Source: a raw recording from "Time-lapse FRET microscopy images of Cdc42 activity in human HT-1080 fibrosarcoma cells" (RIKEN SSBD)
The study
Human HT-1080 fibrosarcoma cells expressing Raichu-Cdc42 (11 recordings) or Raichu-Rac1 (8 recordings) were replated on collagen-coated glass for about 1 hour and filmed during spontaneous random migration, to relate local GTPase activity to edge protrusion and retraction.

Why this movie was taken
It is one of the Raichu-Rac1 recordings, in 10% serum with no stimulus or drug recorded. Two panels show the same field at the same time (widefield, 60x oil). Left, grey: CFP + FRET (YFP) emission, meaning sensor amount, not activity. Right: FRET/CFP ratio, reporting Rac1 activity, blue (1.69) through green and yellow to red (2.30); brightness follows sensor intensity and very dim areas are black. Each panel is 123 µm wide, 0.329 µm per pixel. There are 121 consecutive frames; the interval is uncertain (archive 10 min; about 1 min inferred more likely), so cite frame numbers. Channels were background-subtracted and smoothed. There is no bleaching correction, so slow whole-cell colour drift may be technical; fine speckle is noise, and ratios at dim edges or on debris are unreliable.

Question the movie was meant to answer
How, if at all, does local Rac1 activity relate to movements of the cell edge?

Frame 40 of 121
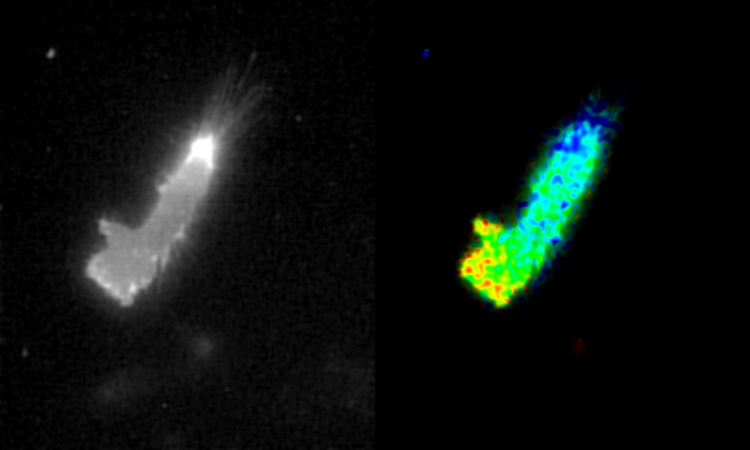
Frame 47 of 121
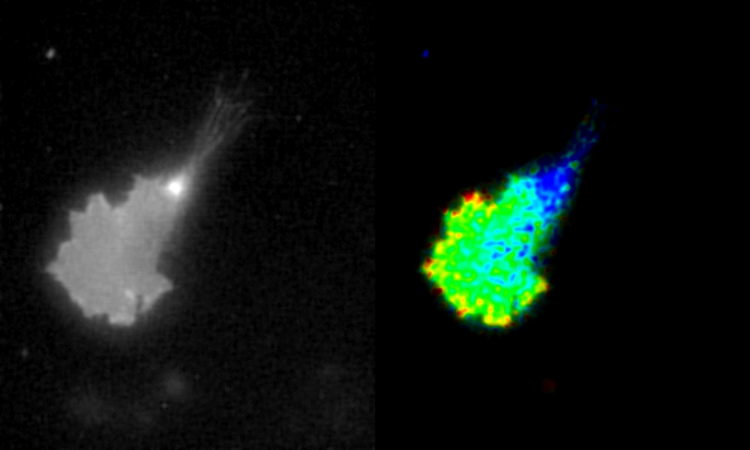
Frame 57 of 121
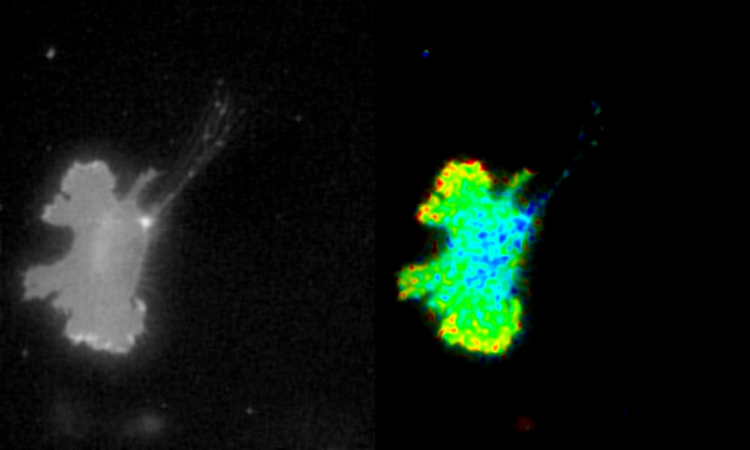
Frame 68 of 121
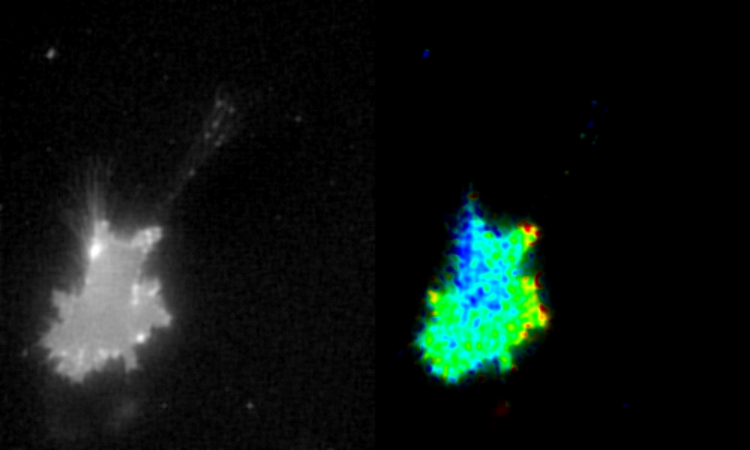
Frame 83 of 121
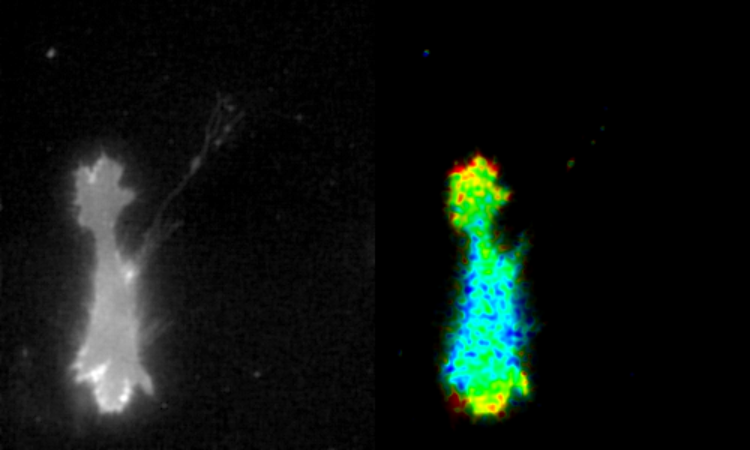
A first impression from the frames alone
A rebound of Rac1 activity follows several recoils at the very end that just collapsed. In the frames, after the collapse at 38-40 the ratio rises just beyond the knob at 42-43 and a stub grows; after 66-68 a bump gains Rac1 by 69-70 and becomes a front by 83; after 104-106 activity returns at the stump by about 110-114. Two rebounds fail and one becomes a front. A recently inactive, contracted end might be expected to stay off. Inference: released tension, slack membrane or an end to RhoA/myosin inhibition makes the stump excitable for a few frames; fate may depend on adhesion. Chance bud placement is the main alternative.

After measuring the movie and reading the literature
Rac1 often recovers where the cell just recoiled
After a lobe of a crawling cancer cell snaps back, Rac1 activity at the remaining stump usually climbs back (41 of 47 recoils in four cells), but the climb is about what the ordinary link between edge movement and Rac1 predicts, and new lobes were not clearly more common there (20 of 46) than at other quiet, low-Rac1 edges (35 of 97).

First, what came out against the idea. The proposed special excitability of a recoiled end is not needed: once the ordinary relation between past edge movement and Rac1 is allowed for, no excess remains after recoil (21 of 47 events positive, p=0.82). Its mechanism could not be tested, because tension, RhoA and adhesion were not imaged.

What is seen is real. When a lobe of this HT-1080 cell loses its grip it snaps back, leaving a blunt stump, a sensor-rich knob and a fan of fibres, and Rac1 activity returns at the stump. After the 38-40 recoil a small patch beyond the knob brightens at 42-43 and a stub grows until it collapses at 46-47. After 66-68, bright pixels at the stump go from -0.08 to +0.12 relative to the cell median by frame 71, and the bump becomes a front. After 104-106 activity appears by 111-112 and is lost by 119-120.

These were memorable cases. Of 11 measurable large recoils in this movie, three rose more than matched quiet edge; one of those (ending f20) was not on the list, and f40 was not among the three. Stumps beat their controls in only 5 of 11.

Across four movies the average recovers from about -0.09 to +0.01 within seven to ten frames; 41 of 47 rise. Quiet edge with the same starting ratio rises less (0.016 versus 0.074), also with intensity matched, so regression to the mean does not suffice. Dim pixels do not create it, though rise and brightness change correlate (0.56), and the averages include recoils that show nothing.

The difference from quiet edge is what retraction followed by its end should give. Low Rac1 during retraction is known. Models trained away from large recoils predict the recovery even in left-out cells and from past movement alone. One of 16 variants disagrees (0.022, p=0.004), but not with the tested cell left out; one movie is poorly fitted. Recovery reaches the cell median, not above the usual edge level. Its size follows regrowth (rho 0.74), not recoil size, and regrowth is not clearly more common at stumps (20 of 46) than at low-ratio quiet edge (35 of 97; p=0.46). Events within a cell are not independent, so a modest effect could be missed.

The matched paper, PMC4669460, reports that retraction precedes inactivation and protrusion precedes activation of Rac1 in these cells. This is that rule at its most dramatic; only the recoil-aligned description is added. PMC4766498 and PMC10724141 describe similar coupling elsewhere.

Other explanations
1. Recoil-specific excitability through released tension, slack membrane or an end to RhoA/myosin inhibition: about 10%. For: rise 0.074 versus 0.016 in ratio-matched quiet edge (47 events; 34 of 47 above control); 0.075 versus 0.002 with intensity also matched (46 events), same direction in four cells. Against: controls were not matched on preceding retraction; with past movement modelled the excess disappears. No dependence on recoil area, no clear excess of regrowth; net re-extension is if anything lower at stumps (-25 versus -2 um2, p=0.07). The mechanism itself is untested: tension, RhoA, myosin and adhesion were not imaged and tails were not cut.

2. Regression to the mean: rejected as the whole cause; ratio-matched edges rise much less.

3. Chance bud placement: fits the uneven outcomes and unremarkable regrowth frequency. It complements the best explanation and probably accounts for the selected cases.

4. Optical or processing artefact (dim rim, thickness, knob clearing): about 5%. Rise persists in bright pixels (0.075 versus 0.017) and with intensity matching. Rise and intensity change correlate (0.56), so some contribution remains possible.

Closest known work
Nearest: PMC4669460 (opened, passages). Same cell line and sensors; edge movement leads Rac1 activation/inactivation. Differs in not isolating large recoils. Left as new: only a recoil-aligned description of the stump, which that rule largely predicts.

PMC4766498 (opened, passages): REF52 fibroblasts under PDGF or Y-27632 pulses. Edge Rac1 rises in protrusion and switches off on retraction, with a second edge-distal Rac1 zone during retraction. Differs: drug-driven; not a recovering tip.

PMC10724141 (opened, passages): Rac activity maximal with protrusion at about zero delay, Rho later. Differs: ordinary cycles.

PMC7380942 (opened, passages): GTPase waves reach the rear; after rear retraction the low-Rac1, high-RhoA pattern resumes. Differs from the recovery here.

PMC7153896 (opened, passages): cells on microlanes stop and repolarise; no Rac1 at recoiled stumps in those passages.

PMC13279283 and PMC5305267 (not opened, search openings only): coupling of membrane tension with Rho, Rac and polarity. Leads, not tests.

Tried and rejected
- Fixed disk for the frame 104-114 event: too little cell in it at 106-110; tracked tip used as well.
- 5-um tip average for the frame 40 event: hid a small patch, so the area beyond the knob was measured separately.
- Quiet-edge matching alone looked strongly positive (p about 1e-5), but treats events from four cells as independent and omits prior retraction; replaced as deciding test by movement-history models.
- First movement model used future movement and the tested cells' own data; repeated without either, same conclusion.
- Dose response with recoil size: none (rho 0.19 raw, 0.03 after controls).
- A red out-of-focus object in Rac1_cell03 forced a ratio cut-off; neighbouring pixels may still be affected.
- Cannot be run here: cutting tails, RhoA or tension readout, minutes-scale timing (interval uncertain), Cdc42 or dead-sensor control.
- Searches for retraction-induced spreading and tension release gave no direct Rac1-at-stump report.

